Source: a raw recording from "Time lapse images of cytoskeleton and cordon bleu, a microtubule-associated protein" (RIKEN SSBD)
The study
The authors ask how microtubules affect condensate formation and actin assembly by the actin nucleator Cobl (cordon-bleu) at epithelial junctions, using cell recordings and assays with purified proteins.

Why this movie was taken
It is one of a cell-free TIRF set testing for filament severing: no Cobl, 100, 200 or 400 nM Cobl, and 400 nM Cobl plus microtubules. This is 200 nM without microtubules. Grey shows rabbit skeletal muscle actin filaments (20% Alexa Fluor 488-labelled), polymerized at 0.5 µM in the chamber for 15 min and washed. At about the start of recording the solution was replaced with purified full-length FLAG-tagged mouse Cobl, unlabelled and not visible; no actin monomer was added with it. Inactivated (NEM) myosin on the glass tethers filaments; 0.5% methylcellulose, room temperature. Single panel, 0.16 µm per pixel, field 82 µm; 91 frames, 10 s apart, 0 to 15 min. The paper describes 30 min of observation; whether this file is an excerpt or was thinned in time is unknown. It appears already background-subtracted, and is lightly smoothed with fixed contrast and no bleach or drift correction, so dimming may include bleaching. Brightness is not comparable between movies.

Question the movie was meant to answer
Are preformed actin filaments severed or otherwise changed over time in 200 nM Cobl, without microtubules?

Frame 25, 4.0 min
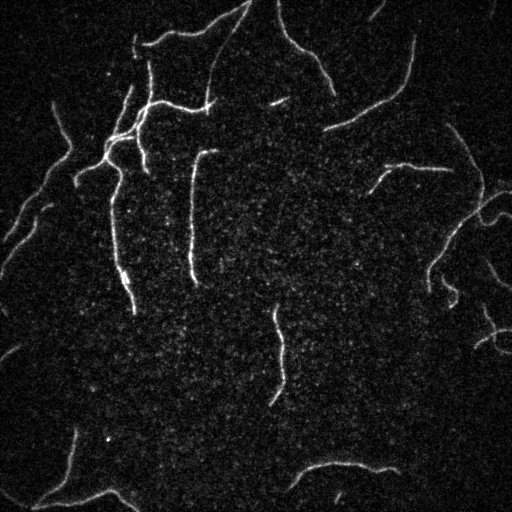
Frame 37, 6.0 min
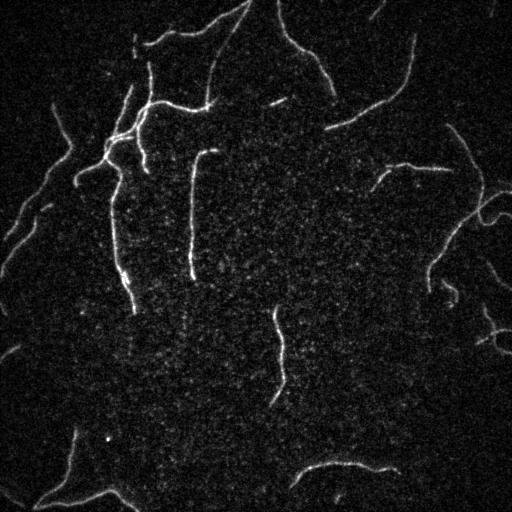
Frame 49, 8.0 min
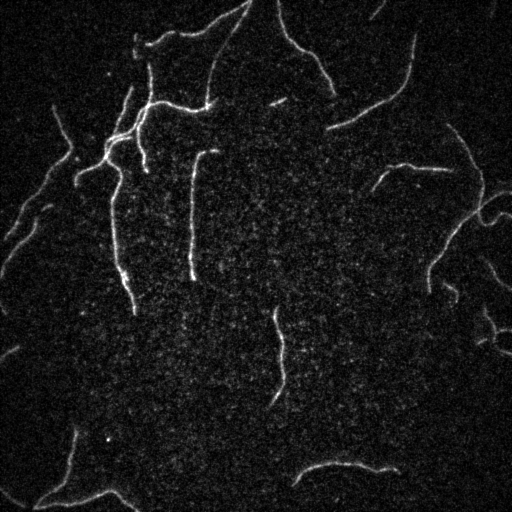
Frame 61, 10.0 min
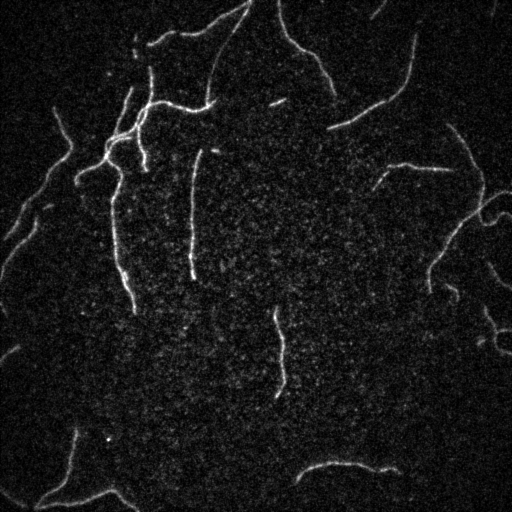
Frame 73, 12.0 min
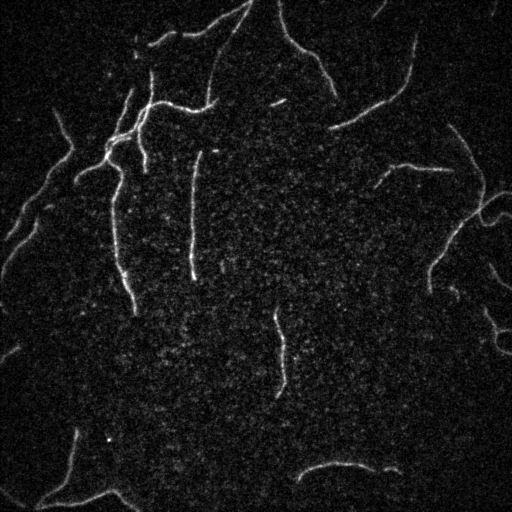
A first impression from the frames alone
Some severed stubs survive far longer than free ADP-actin ends would allow. The stub is about 1.3-1.4 µm long when it separates at 3 min and still near 1 µm at 15 min. Its original outer tip hardly moves; what little it loses is on the cut side. At 2.7 nm per subunit it holds about 500 subunits, so one barbed end losing the 5.8 per second quoted in the notes would erase it in under 2 min. The left-hand piece also persists as a dot to the end, whereas the fragment of the arch and the piece below it melt away. Some cut products are therefore protected. Bound Cobl capping the new barbed end, a myosin tether at the end, or light-crosslinked protomers could each do this. If Cobl stays on the end it creates, severing would not lead straight to disassembly.

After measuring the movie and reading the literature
Short cut actin pieces outlast a textbook rate
A short actin piece broken off in the presence of the protein Cobl lasts to the end of the movie, but two uncut short filaments followed without Cobl last as long, so lasting this long does not by itself show that Cobl protects a cut end; no cut piece without Cobl was compared.

The deciding tests could not be made: no piece cut without Cobl was compared, polarity is unmarked and Cobl is unlabelled. What follows is a narrower claim.

The first reader saw that a short actin piece, cut from a bent filament in 200 nM Cobl, outlasts what a bare end should allow. The piece is real. It is 1.32 µm long at frame 19 and 0.90 µm at frame 91, losing 0.27 subunits per second. A synthetic piece losing 5.8 per second is gone within about 90 s. Two details were wrong: the left-hand piece halves, 2.8 to 1.5 µm, and the arch fragment is still there, though shrinking, at the last frame. In all, 4 of 4 cut pieces measured, three here and one at 400 nM, remain in the last frame, after 2.5 to 15 min.

The yardstick does not fit this chamber well. The 5.8 per second was measured in flow on filaments free along their length. Here, 0 of 175 pre-existing ends in the four Cobl movies averaged above 1 per second, with the caution that the tracker could drop very fast ends and that averages hide pauses. Fresh cut ends are more varied: 2 of 6 ran at about 1.6 and 2.2 per second, none at 5.8.

Without Cobl, 2 of 2 hand-picked uncut short filaments lasted the whole movie, one unchanged and one losing about 0.2 per second, close to the stub. Lasting this long therefore does not require Cobl. This does not meet the reader's refutation test in full, since those filaments are uncut, were chosen because they could be followed, and most automatic short tracks there were lost.

What remains is unequal ends. Two of three breaks have one faster and one slow end, as barbed and pointed ends would give (inference). The stub's break has two slow ends, which polarity alone does not explain; a tether, a crosslink, leftover monomer or bound Cobl could. Cobl capping is unlikely, about 8%, because a cut end in the same movie is fast, but it is not excluded.

Processing could matter for lengths, not for persistence: the file is smoothed, uncorrected for drift and bleaching, and may be an excerpt of 30 min, so later fates are unseen. It is a single TIRF plane; some end positions were read from profiles projected on one axis, which slightly understates oblique movement.

The nearest paper opened, PMC3181223, already reports pauses and notes slower surface-affected rates. The source paper was not found.

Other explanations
1. Polarity decides which cut ends are fast (about 50% as a contributor). For: 2 of 3 breaks have one faster and one slow end (about 2.2 and 0.3/s; about 1.6 and under 0.5/s). Against: the stub's break has two slow ends; polarity is inferred.
2. Tether contact or light-made crosslink at some ends (about 45% as a contributor). For: published pauses and surface effects. Against or untested: no dose or density series; PMC4375888 finds light-induced dimers do not explain its pointed-end pauses.
3. Residual monomer (about 40% as a contributor). For: actin was at 0.5 µM before the wash. Against: two cut ends at 1.6-2.2/s; monomer unmeasured.
4. Cobl caps or holds the new end (about 8%). For: both stub-break ends are slow; Spire, another WH2-repeat protein, caps barbed ends; no cut piece without Cobl excludes it. Against: uncut pieces persist without Cobl; two cut ends in Cobl, one in the same movie, are fast; a review lists Cordon-Bleu as nucleating, severing and aiding barbed-end addition.
5. Imaging artefact (under 5%): bleaching, smoothing and half-maximum choice can shift a length by a fraction of a micrometre, not create a piece for 12 min.

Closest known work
Nearest: PMC3181223 (passages opened), origin of the 5.8/s. Same: single Alexa488-actin filaments depolymerizing, with pauses that build up over about 10 min; it notes much slower ADP rates elsewhere, possibly from filament-surface contact. Differs: held only at the seed, in flow, no severing, no Cobl. Left as new: only the unequal rates among a few pieces cut in full-length Cobl, cause untested.
PMC4375888 (opened): NEM-myosin tethers; barbed off-rate 1.6/s (ATP-actin, extrapolated), pointed 0.4/s, pointed ends mostly paused. Differs: monomer present, no Cobl.
PMC10692737 (opened): control barbed ends 3.6/s after washout in flow, which is faster than any end here. Differs: CAP.
PMC3934834 (opened): Spire caps barbed ends. Differs: not Cobl.
PMC4506460 (opened): review listing Cordon-Bleu activities.
PMC4559358 (opened): states that a WH2-containing human Cobl fragment severs filaments; no end-lifetime data in the passages read.

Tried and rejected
Automatic short-filament tracking: in the no-Cobl movie only 14 of 51 listed short tracks reached the last window, the rest ending by loss or merging, and some survivors had shrunk to dots, so dissolving and losing track cannot be told apart. The hand-placed boxes that replaced it favour survivors. The same run's median length change per unbroken track was -0.82 µm (200 nM, n=7), -0.27 (none, 8), -0.19 (100, 11), -0.31 (400, 14) and -0.10 (400 + microtubules, 28): 200 nM shrank most, with no dose order; small n. Tip tracking was not run without Cobl because filaments swivel, and some main-movie traces jump (such as loss 2.20 with step 3.11; others negative to -0.94). My first draft said the arch-side end was still and that the stub's cut side at 0.43/s matched a pointed end; both ignored drift and are withdrawn. Two short filaments with microtubules shrink slightly (2.11 to 1.79, 1.63 to 1.52 µm). A first script failed on an import. No analysis call remained for the revision, so drift corrections here are arithmetic.

